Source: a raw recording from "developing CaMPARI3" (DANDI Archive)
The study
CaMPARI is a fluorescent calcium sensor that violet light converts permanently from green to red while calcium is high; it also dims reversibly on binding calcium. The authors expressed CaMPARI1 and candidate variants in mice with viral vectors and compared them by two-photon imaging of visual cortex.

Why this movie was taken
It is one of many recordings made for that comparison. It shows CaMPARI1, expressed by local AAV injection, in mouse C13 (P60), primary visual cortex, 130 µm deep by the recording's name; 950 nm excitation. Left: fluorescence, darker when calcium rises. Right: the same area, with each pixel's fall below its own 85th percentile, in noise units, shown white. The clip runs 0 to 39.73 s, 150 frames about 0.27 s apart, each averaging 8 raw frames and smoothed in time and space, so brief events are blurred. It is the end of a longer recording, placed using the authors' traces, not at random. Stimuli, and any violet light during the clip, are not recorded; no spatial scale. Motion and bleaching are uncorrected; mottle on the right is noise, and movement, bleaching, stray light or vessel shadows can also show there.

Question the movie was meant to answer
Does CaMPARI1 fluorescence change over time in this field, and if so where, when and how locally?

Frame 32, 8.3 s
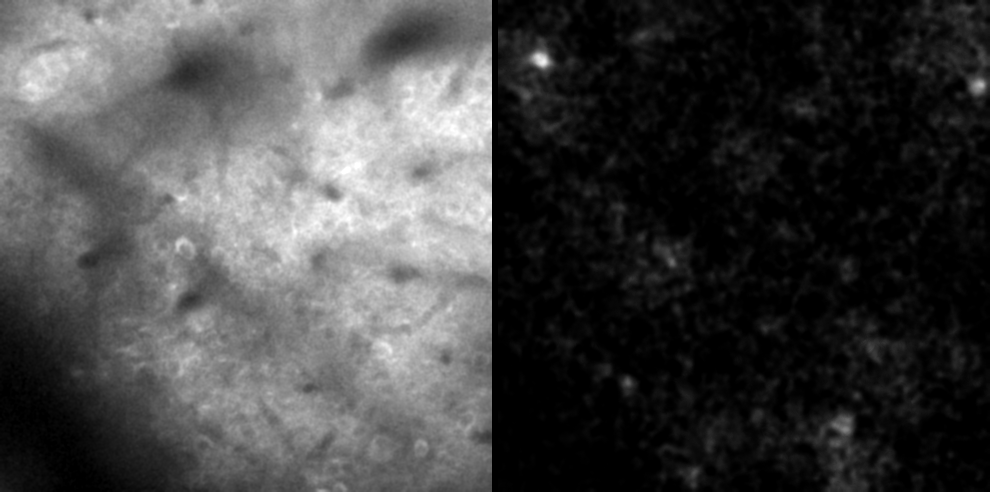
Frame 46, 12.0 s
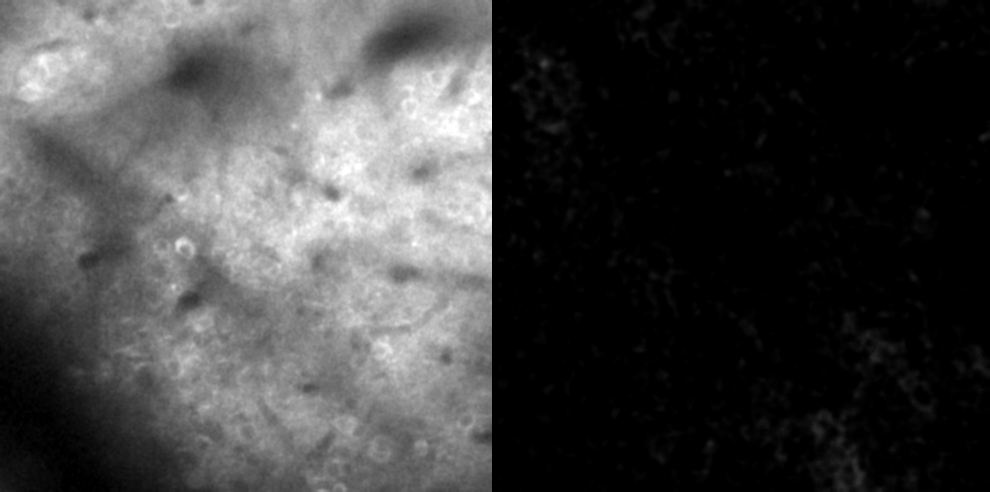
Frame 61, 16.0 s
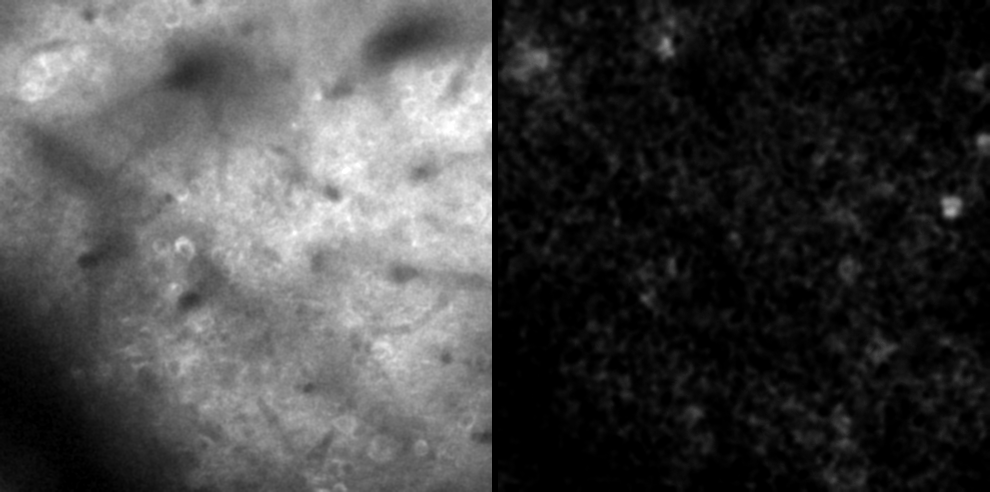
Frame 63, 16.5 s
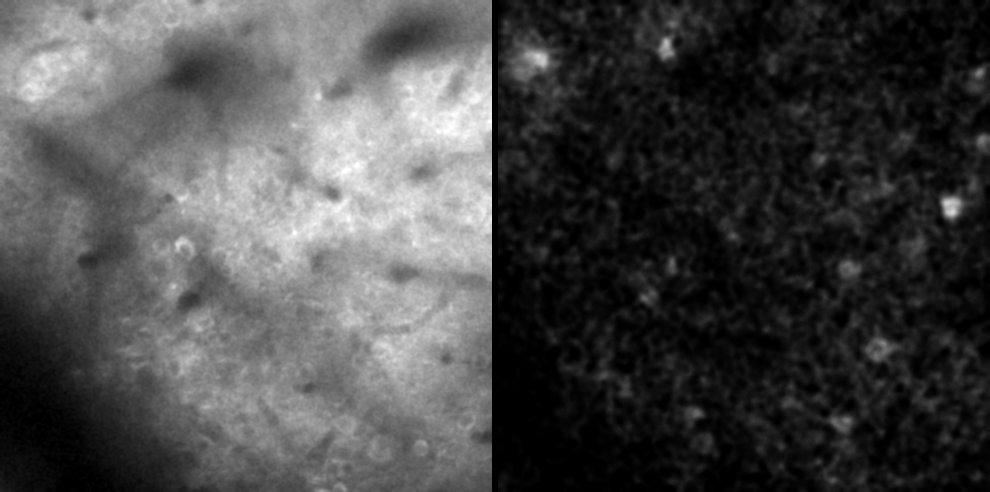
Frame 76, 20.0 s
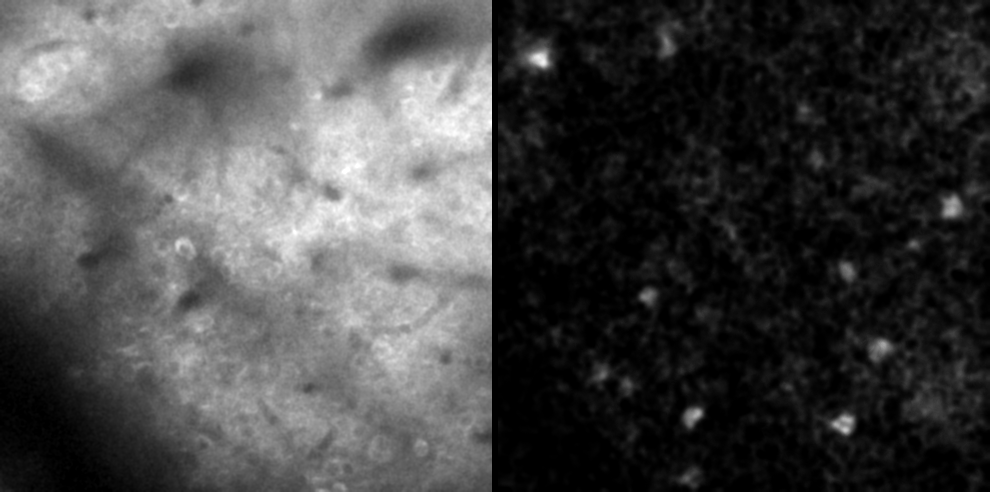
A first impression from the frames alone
Recovery is faster than CaMPARI1's reported calcium release allows. Seen: neuropil dimming falls from about 2% to 0.7% between 8.3 and 9.1 s, and from about 3% to 1.6% between 20.0 and 20.8 s. These are halving times under about 1 s, and temporal smoothing can only lengthen them. Most compact sites are nearly gone by 21.3 to 21.6 s. Known: the purified-protein half-time cited in the notes is 2.4 s. A signal paced by that release should not recover this fast, so the notes' use of slow release to explain persistent dimming is incomplete. Inference: release may be faster at brain temperature or from partly loaded sensor, or part of the shared wave may not be calcium (blood volume or brightness).

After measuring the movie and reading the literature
Fast rebrightening follows an unrecorded 12-second cycle
After two of three dimming waves in mouse visual cortex the calcium sensor's glow recovers within about a second, faster than its test-tube calcium release would give, but the waves follow a 12-second rhythm that fits an unrecorded visual stimulus, the speed is less clear in a second recording, and warmth alone could explain it.

CaMPARI1 dims on binding calcium, so rebrightening cannot outrun calcium leaving the sensor unless something else changes brightness. The first reader saw rebrightening faster than the purified protein's 2.4 s half-time. The deciding tests, raw frames, stimulus times, an inert fluorophore and release at 37 °C, cannot be run here.

Counter-evidence first. The fast field drop follows two of three waves here; the third ends slowly. Aligned to inferred offsets, the six-wave field half-time is 2.34 s (1.5 s here). Equally steep brightening starts from the chosen baseline, so the reader's halving times are not release times. The excerpt and events were selected, which favours fast ones.

The two drops are nevertheless real: -2.09% to -0.67% and -2.87% to -1.60% in 0.8 s, in nearly all of 132 tiles. Smoothing cannot speed a decay: a smoothed 2.4 s decay would keep 80%. In-plane shift is 0.1 px or less and the change scales with brightness; slight axial motion is not excluded.

The reader missed the clock. Falls come 12.0 s apart. Folding at 12 s explains 86% of field variance here and 75% in a second recording of this animal. Placed by raw frame number, all five other recordings match this phase within 1.25 s, though V15 D5 fits 12 s poorly. The likely source laboratory used 4 s gratings with 4 or 8 s grey. I infer a grating response that ends when rebrightening begins.

Compact sites, with local surround subtracted, test release better. Here they recover with a half-time of 0.96 s (22 site-waves) or 0.89 s (18, chosen on onset alone); none of 200 injected 2.4 s draws gave this, even with a fading drive. The second recording gives 2.34 or 1.39 s, and with one selection two of six waves are slower than 2.4 s. A cruder test left five of six waves compatible with 2.4 s but only three of six with 1 s. So faster recovery is supported in one recording of one animal and partly repeated.

The cause is untested. Related calmodulin sensors release faster at 37 than 20 °C, and culture kinetics already differed from purified CaMPARI, so warmth or partial loading would make this ordinary. GFP dims to gratings through blood absorption; a coarse vessel test saw no dilation. Resting dimming above 5.7% with calcium dipping below rest could reconcile the field with 2.4 s.

The caution that 2.4 s release is incomplete is fair; 'faster than CaMPARI1 allows' holds only against the purified-protein number. Nearest is PMC6202339; new is only this living-cortex estimate.

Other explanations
1. Haemodynamic absorption as a material part of the field change (about 35%; dominant 10%). For: GFP dims to gratings in mouse V1; field-wide, multiplicative. Against: in 19 dark patches taken as vessels, area was slightly smaller, not larger, when the field was dim (r=+0.42 with field brightness), a coarse test that does not see surface vessels; compact sites keep 4-10% local contrast.
2. Wrong zero: resting calcium already dims the sensor and calcium falls below rest after the grating (about 15% as whole cause). With 0.29/s release it is strictly possible if resting dimming exceeds 5.7% of F at the first wave's end and 3.4% at the second's; 8.4% in the 115 um movie; 2.6% here if release is twice as fast. Kd 134.7 nM and dF/F 5.9 make such a load plausible (inference). Against: needs almost unopposed release for about a second; mere return to rest is hardly faster than koff (inference).
3. Partly loaded sensor releases faster (cannot tell). In culture, relative unbinding rates depended on spike number and differed from stopped flow.
4. Surround subtraction or site choice makes sites look fast (about 15%). For: site selection moves the second recording from 2.34 to 1.39 s. Against: both selections give 0.9-1.0 s here.
5. Axial motion, laser or detector gain as main cause (under 10%). For: fine contrast correlates 0.48 with the field. Against: cycle locking across recordings, different sites in different waves.
6. Additive screen light (under 3%) or smoothing (rejected).

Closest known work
Nearest: PMC6202339 (opened in passages): CaMPARI1 koff 0.29/s in purified protein; in cultured neurons relative unbinding rates depended on spike number and differed from stopped flow. Left as new: an estimate in living mouse cortex, 3 waves in one recording, only partly repeated in a second of the same animal.
PMC9871923 (opened in passages): CaMPARI1 dimming to 4 s gratings in V1; same preparation and likely protocol, no recovery kinetics found.
PMC5138832 (opened in passages): GCaMP6 variants' fluorescence decay 2-5 times faster at 37 than 20 °C. PMC4630588 (opened in passages): GCaMP3 koff 1.5 to 5.3/s. Both the same class of sensor, not CaMPARI.
PMC12119086 (opened): GFP in V1 dims during gratings; awake mice, no CaMPARI.
PMC5519560 (not opened, abstract): neuropil responds reliably to gratings.
Fosque 2015, the original CaMPARI paper, was not found in the searches and not read.

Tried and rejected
Free-floor fits on single sites: injected 2.4 s decays returned 0.6-21 s, so only group averages with injection controls were kept.
Whole-wave model, common 4 s drive: sites 1.6 s (both-window) or 1.1 s (onset-only), field 1.1 s, none of 150 injected 2.4 s sets at or below 1.6 s. Not relied on, since it leans on the wave's rise; the decay-only fit gives a slower field.
8 s cycle: explains 8% and 3% of variance, against 86% and 75% at 12 s. With only three cycles, 13 s also explains 65-73%.
Vessel dilation by dark-patch area: none seen, coarse test.
Additive light, in-plane drift and smoothing: rejected as main causes.
Not possible here: unsmoothed raw frames, stimulus times, inert fluorophore, temperature series.

